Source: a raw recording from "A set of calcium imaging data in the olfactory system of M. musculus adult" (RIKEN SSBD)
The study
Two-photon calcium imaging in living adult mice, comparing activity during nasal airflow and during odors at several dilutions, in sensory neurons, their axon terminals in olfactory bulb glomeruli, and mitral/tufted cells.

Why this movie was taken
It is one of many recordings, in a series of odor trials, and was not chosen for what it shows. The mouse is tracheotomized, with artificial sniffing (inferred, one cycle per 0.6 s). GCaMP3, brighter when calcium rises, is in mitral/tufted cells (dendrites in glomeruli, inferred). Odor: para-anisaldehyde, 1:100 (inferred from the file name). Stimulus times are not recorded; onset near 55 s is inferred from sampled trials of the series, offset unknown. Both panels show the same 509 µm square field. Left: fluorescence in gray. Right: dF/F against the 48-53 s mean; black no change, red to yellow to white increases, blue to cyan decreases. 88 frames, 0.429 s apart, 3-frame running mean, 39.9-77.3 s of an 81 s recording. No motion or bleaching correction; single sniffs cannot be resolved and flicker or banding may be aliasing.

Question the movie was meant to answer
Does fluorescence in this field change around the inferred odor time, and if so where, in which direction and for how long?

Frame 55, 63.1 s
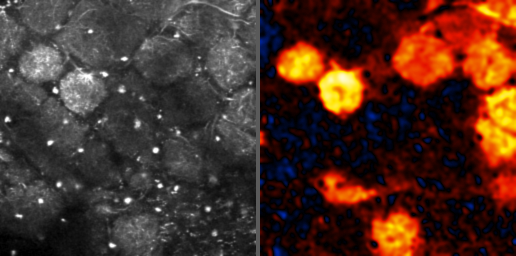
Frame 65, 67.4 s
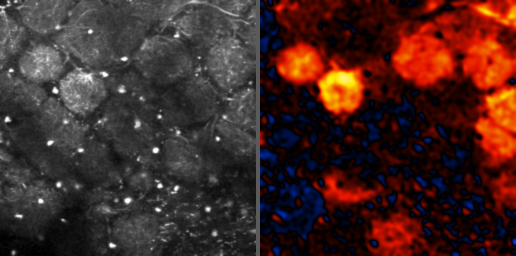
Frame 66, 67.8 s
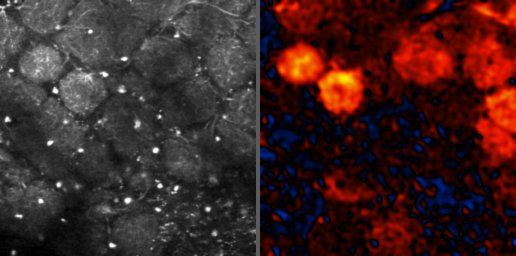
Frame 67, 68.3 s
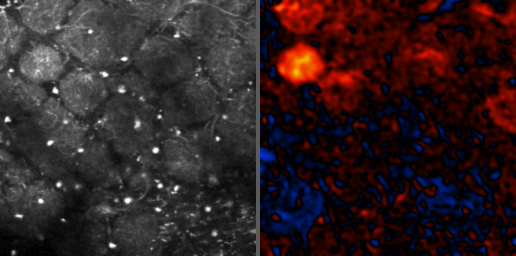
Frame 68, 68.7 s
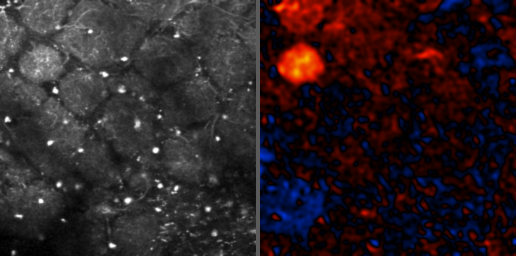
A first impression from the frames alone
One glomerulus creeps up during the odor and peaks as the other glomeruli switch off. Seen: this territory stays near baseline while its neighbours are strongest. It rises slowly from about 61 s to about 11% at 67.4 s, jumps to about 23% at 68.3 s as nearly all responders collapse, then eases. The notes report the same course in two other recordings of this field and odor. Inference: a slow ON component appears to be joined by an OFF component in one glomerulus. Candidates are release from lateral inhibition, rebound depolarization, or a receptor driven by low odor concentration during washout after being blocked at high concentration. The last would be peripheral antagonism rather than circuit inhibition. A simple falling-concentration account predicts rising input during decay but does not explain the creep before offset.

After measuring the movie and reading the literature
One glomerulus peaks just as odor ends
In one mouse's olfactory bulb, one glomerulus stayed near baseline while its neighbours responded to a smell, brightened slowly in the second half of the smell, and jumped to its peak just as they switched off, in all three recordings examined.

Each olfactory glomerulus gathers input from one receptor type, and mitral/tufted dendrites inside it carry the bulb's output. In this field most glomeruli that respond to para-anisaldehyde do so at once (about 55 s), adapt over 12 s, and collapse together near 68 s. One glomerulus at the upper-left edge differs. What causes the difference cannot be tested here: there is no valve record, air-only trial, other dose or other duration.

SEEN. In 3 of 3 recordings of one field in one mouse, it stays near baseline while its neighbours are strongest, climbs from about 62-65 s, and steps to a peak of 28, 23 and 19% at 68.3-68.7 s, halving in two to three seconds. The climb is at least twice as steep as any baseline drift over an equal window. The step coincides with the neighbours' fall; the 3-frame mean prevents ordering the two. Of 18 separate quiet disks elsewhere, none shows both climb and step, although two show a smaller repeatable step. Motion across the offset is about 0.1 pixel and uncorrected data agree. The signal fades toward the gap facing the late responder, so it is not spill. Weak points are a slow 5-10% fall in puncta contrast, a poor match of creep and offset maps in recording 3 (0.38), and a territory cut by the image edge. The observation is confirmed for this glomerulus.

INFERRED. 'Slow ON plus OFF component' is a fair description; its mechanism is open. Release from strong neighbours alone fails, because it predicts equal brightness before odor. Subtracting a strong glomerulus from a late, outlasting one reproduces the order of events and transfers between recordings, but explains only 38-51% of variance and falls short of the peak (11-14% predicted, 17-25% seen). No dip reveals inhibition directly. I therefore give masked, long-lasting drive about 40%, and a non-monotonic response to falling concentration about 30%. The reader dismissed falling concentration too quickly as a cause of the creep: depletion or adaptation could lower effective drive before offset. Its own problem is the missing onset transient. Receptor antagonism is untested by postsynaptic imaging of one odor. Rebound suits two other territories better, since this one starts rising before offset.

CONTEXT. Mitral cells that ramp and others with off-responses are known, as are duration-tracking OFF interneurons and rebound and mitral/tufted glomeruli that respond less at high concentration. Only the combination in one glomerulus was not found in print. The source paper was not accessible; its Fig. S4 may show these trials. Logged odor durations, lower dilutions and sensory-axon imaging of this glomerulus would separate the two leading accounts.

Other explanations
1) Non-monotonic response to falling effective concentration (sensory depolarization block or self-antagonism at high dose, or bulb-level non-monotonic tuning): about 30%. For: peak in washout; contrary to the first reader it can also explain the creep if delivered concentration falls during the 12 s or adaptation lowers effective drive. Against: no onset transient when the preferred range is crossed upward (55-58 s: at most 4.2, 2.0, 2.9%, with no peak), though a fast crossing could be missed. The specific claim of peripheral antagonism is untested: one odor, postsynaptic imaging. 2) Post-inhibitory rebound: about 12%. For: two other territories brighten at and after offset, and one lies below baseline during odor in two of three recordings (+0.2, -4.5, -3.4%). Against: no dip here and the rise begins about 3-6 s before offset. 3) Pressure or mechanosensory response to the valve: about 8%; does not explain the creep; no onset counterpart; needs air-only trials. 4) Motion, focus or optical spill: about 7%; argued against by registration, a signal that fades toward the gap facing the late responder, and 0 of 18 control disks. For: drifting puncta contrast. 5) Late arrival of odor at a poorly ventilated region alone: about 3%; no reason for a jump at offset.

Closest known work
NEAREST: PMC4219419 (opened in passages; two-photon imaging of mouse bulb cell types): mitral cells had varied slow dynamics, some with a persistent increase during a long stimulus, and occasional off-responses; almost 1000 tufted cell-odor pairs showed none. Same: slow ramp and OFF both exist in bulb output. Different: single cells; the passages read do not describe ramp then OFF peak in one glomerulus. PMC3578271 (opened in passages): juxtaglomerular OFF cells whose latency followed odor duration; rebound in 4/7 inhibited neurons. Same: offset-locked rise, with the duration control missing here. Different: interneurons; no pre-offset creep in passages read. PMC11908152 (opened in passages, a check, preprint): nearly half of mitral/tufted glomeruli rise then fall with concentration, explained by intra- and interglomerular inhibition. Same: unit and cell class. Different: no offset peak in passages read. PMC8127944 (opened in passages): extends its response window 1 s after the plume because inhibition can evoke rebound in tufted cells. Different: plumes. PMC7335155 (opened in passages): antagonism in sensory axons; mixtures, not one odor at offset. PMC5719977 (opened in passages): mitral adaptation to continuous odor; no matching passage. PMC4585128 (abstract only): glomerular habituation after 30 s of odor reflects reduced peripheral input. LEFT AS NEW: only the combination of creep and OFF peak in one glomerulus, repeated in 3 trials.

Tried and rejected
In-plane motion; focus change (puncta contrast drifts but has no transient matching the peak; not fully excluded); spill from the late responder (profile and gap ROI); saturation and repeated frames; generic offset brightening (0 of 18 control disks show both parts, 2 of 18 show a step only); release from one strong neighbour alone (fails before and after odor); late-minus-strong model as a complete account (reaches about half to four-fifths of the peak). Ten searches found no paper describing a glomerulus with ramp then OFF peak.

